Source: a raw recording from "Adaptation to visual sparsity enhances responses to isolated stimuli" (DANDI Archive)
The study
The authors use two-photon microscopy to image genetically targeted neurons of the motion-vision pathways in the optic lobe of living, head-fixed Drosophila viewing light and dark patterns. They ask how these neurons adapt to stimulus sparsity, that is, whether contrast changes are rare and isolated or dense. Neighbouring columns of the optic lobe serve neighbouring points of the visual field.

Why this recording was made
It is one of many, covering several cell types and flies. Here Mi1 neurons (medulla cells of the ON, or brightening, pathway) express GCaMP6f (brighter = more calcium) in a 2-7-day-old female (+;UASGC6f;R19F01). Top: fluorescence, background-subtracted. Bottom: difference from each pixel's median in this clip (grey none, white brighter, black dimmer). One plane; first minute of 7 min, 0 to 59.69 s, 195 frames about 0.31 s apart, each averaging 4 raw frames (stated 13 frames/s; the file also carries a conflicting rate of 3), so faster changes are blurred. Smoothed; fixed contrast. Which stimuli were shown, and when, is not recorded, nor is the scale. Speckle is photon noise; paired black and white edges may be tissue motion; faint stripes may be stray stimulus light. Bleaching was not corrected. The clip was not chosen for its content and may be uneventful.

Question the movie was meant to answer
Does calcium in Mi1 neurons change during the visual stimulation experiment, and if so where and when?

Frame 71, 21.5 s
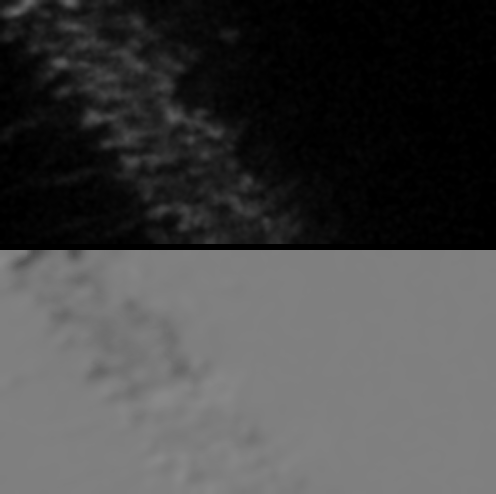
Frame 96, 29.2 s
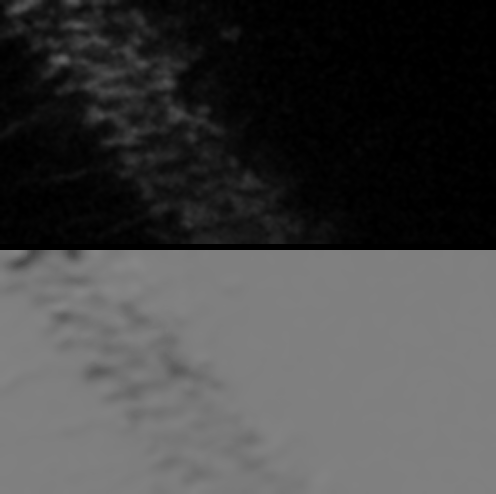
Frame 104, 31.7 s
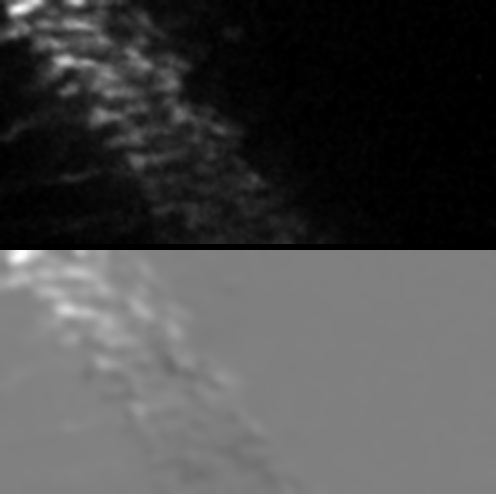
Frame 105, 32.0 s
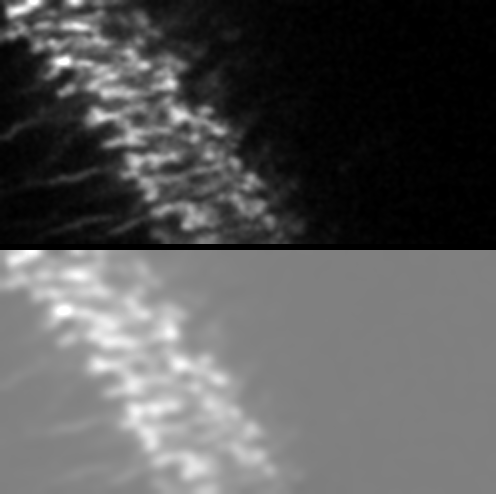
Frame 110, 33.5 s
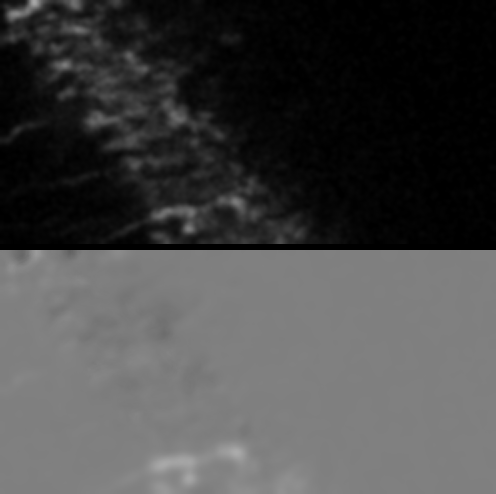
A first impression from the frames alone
Responses to what looks like the same sweep seem to grow from one cycle to the next. Compared one cycle apart, later sweeps look stronger in three steps: 20.0 to 44.3 s, 25.5 to 49.8 s and 32.0 to 56.3 s. The strong 13.5 and 37.8 s sweeps look alike. Bleaching and simple habituation predict the opposite. Inference: Mi1 gain may recover or rise over tens of seconds, as contrast adaptation or a change in behavioural state could cause. The pairs are few, and sampling every 0.31 s can miss a peak, so this may be chance.

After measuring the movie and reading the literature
Weaker sweeps grew on repeat; strong ones did not
In one fly, waves of calcium crossing Mi1 visual neurons recur about every 24 seconds; the two weaker ones came back roughly a third to a half larger, while the total response of the two stronger ones was unchanged, and nothing recorded says whether the neurons or the stimulus differed.

What could not be tested comes first: there is no stimulus log, no behaviour record, no second fly with this sequence (0 of 5 other movies), and only one repeat of each pair. The cause is therefore open.

Mi1 cells relay brightening signals column by column. Here a calcium wave crosses the imaged columns about every six seconds, alternating in direction, and the sequence recurs every 24.3 s. The first reader saw later sweeps looking stronger and proposed a rising gain.

By peak brightness all 4 of 4 pairs are higher the second time, by 9-36%. By integrated response, the reader's own preferred test, they split. The two weaker sweeps grow: 20 to 44 s by 1.48 and 25 to 50 s by 1.27 on the whole band, or 1.33 and 1.37 on a tissue grid. The two stronger do not: 1.03 and 0.98. An earlier presentation of one strong type at 7 s has the same area as those at 32 and 56 s within 2%. Thus 2 of 4 pairs support growth and 2 of 4 speak against a gain change common to all sweeps.

Could processing have made this? Averaging into 0.31 s bins can alter the population peak by 9-15% in simulation, which covers or nearly covers the strong-pair peak gains but not the weak-pair ones. Display clipping is minor. In-plane movement is not responsible, since registration leaves the ratios. Axial movement is not excluded: the weak first-cycle sweeps fall in a stretch of poorer image match, although baseline anatomy agrees with later windows at 0.93-0.98. The excerpt is one minute of seven, so a trend cannot be told from a single step.

Evidence against my reading. Against 'weak sweeps grow': one of 20 measures of the 20-44 s pair falls below 1 (0.83); growth is patchy along the band; the 50 s sweep has a different onset pattern. Against 'strong sweeps are stable': 7 to 32 s rises 1.25 if only the best three bins count and 1.37 by area with another baseline, and indicator saturation could mask growth. Against dismissing it all as noise: sweep-free variation has SD 67 units while the weak sweeps gained 534 and 394, correcting my earlier figure of 666.

The nearest paper I opened reports dark-flash responses in upstream L2 growing through a session even in saline (PMC7485980). What would be left as new is selective growth of the weaker sweep response in Mi1. The dataset record does not mention it; the paper itself was not available. I put that reading at 15%, pending the remaining six minutes with the stimulus record.

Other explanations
1. Selective, lasting growth of the weaker response (sensitisation or sparse-stimulus adaptation), about 20%. For: 2 of 2 weak pairs; above quiet-period noise; in 39 of 40 weak-pair measures. Against: one repeat each, one fly, no stimulus log.
2. Unmatched stimulus (contrast, polarity, position), about 15%. Response maps within pairs correlate 0.91 and 0.83 (strong), 0.87 and 0.76 (weak); the 25->50 s pair is the worst matched.
3. Tissue movement/focus, about 10%. For: weak first-cycle sweeps fall in 20-31 s, when template match falls and frames shift 1-2 half-pixels. Against: baseline structure correlates 0.93-0.98 with later windows after registration; the ratios survive registration; 21.5-24.5 s baseline (981) is no dimmer than 34-37 s (970). Small axial movement is not excluded.
4. General gain or behavioural-state rise, about 10%. For: peaks rise in 4 of 4 pairs, 7->32 s rises 1.25 by best 3 bins, between-sweep level rises from 752 (27.5-31 s) to 979 (52-55.5 s). Against: area flat in 2 of 2 strong pairs. Indicator saturation could hide growth there. No behaviour record.
Display clipping affects up to 0.5% of top-panel pixels at peaks: too little to cause this, and if anything it trims strong peaks.

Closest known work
Nearest: PMC7485980 (passages opened). L2 terminals, GCaMP6f, 100 ms full-screen flashes every 5 s for 6 min: 'the amplitude of the dark flash-induced calcium transients increased over the time course of the experiment' with serotonin or saline. Same: repeated visual responses grow over minutes in a columnar optic-lobe neuron. Differs: L2 rather than Mi1, flashes rather than sweeps, perfused brain, many flies. Left as possibly new: growth confined to the weaker of two sweep responses in Mi1, 2 of 2 pairs in one fly. PMC10256145 (passages opened): contrast normalisation in Mi1/Tm3/Tm1/Tm2 by the surround; stimuli randomised to prevent adaptation; no growth over repeats in passages read. PMC8371135 (passages opened): T5 input opponency, nothing on repeats. Abstracts only: PMC11241008 (olfactory sensitisation), PMC8873261 (mouse cortex sensitisation).

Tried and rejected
Withdrawn: my claim that the weak-pair gain is inside background fluctuation; the cleaner null is SD 67, not 666. Withdrawn in part: sampling as the explanation of peak gains; a single-pixel-like transient gives 1.2-1.4x, but with the sweep's spread across the band only 1.09-1.15x (simulation), enough for 13->38 s and nearly for 32->56 s, not for the weak pairs. Single-baseline measurement (a check gave x1.43, 0.89, 2.20, 0.96 for the four pairs in time order; fragile because neighbouring activity enters the baseline). Focus as main cause. Replication elsewhere (no 24-s cycle).

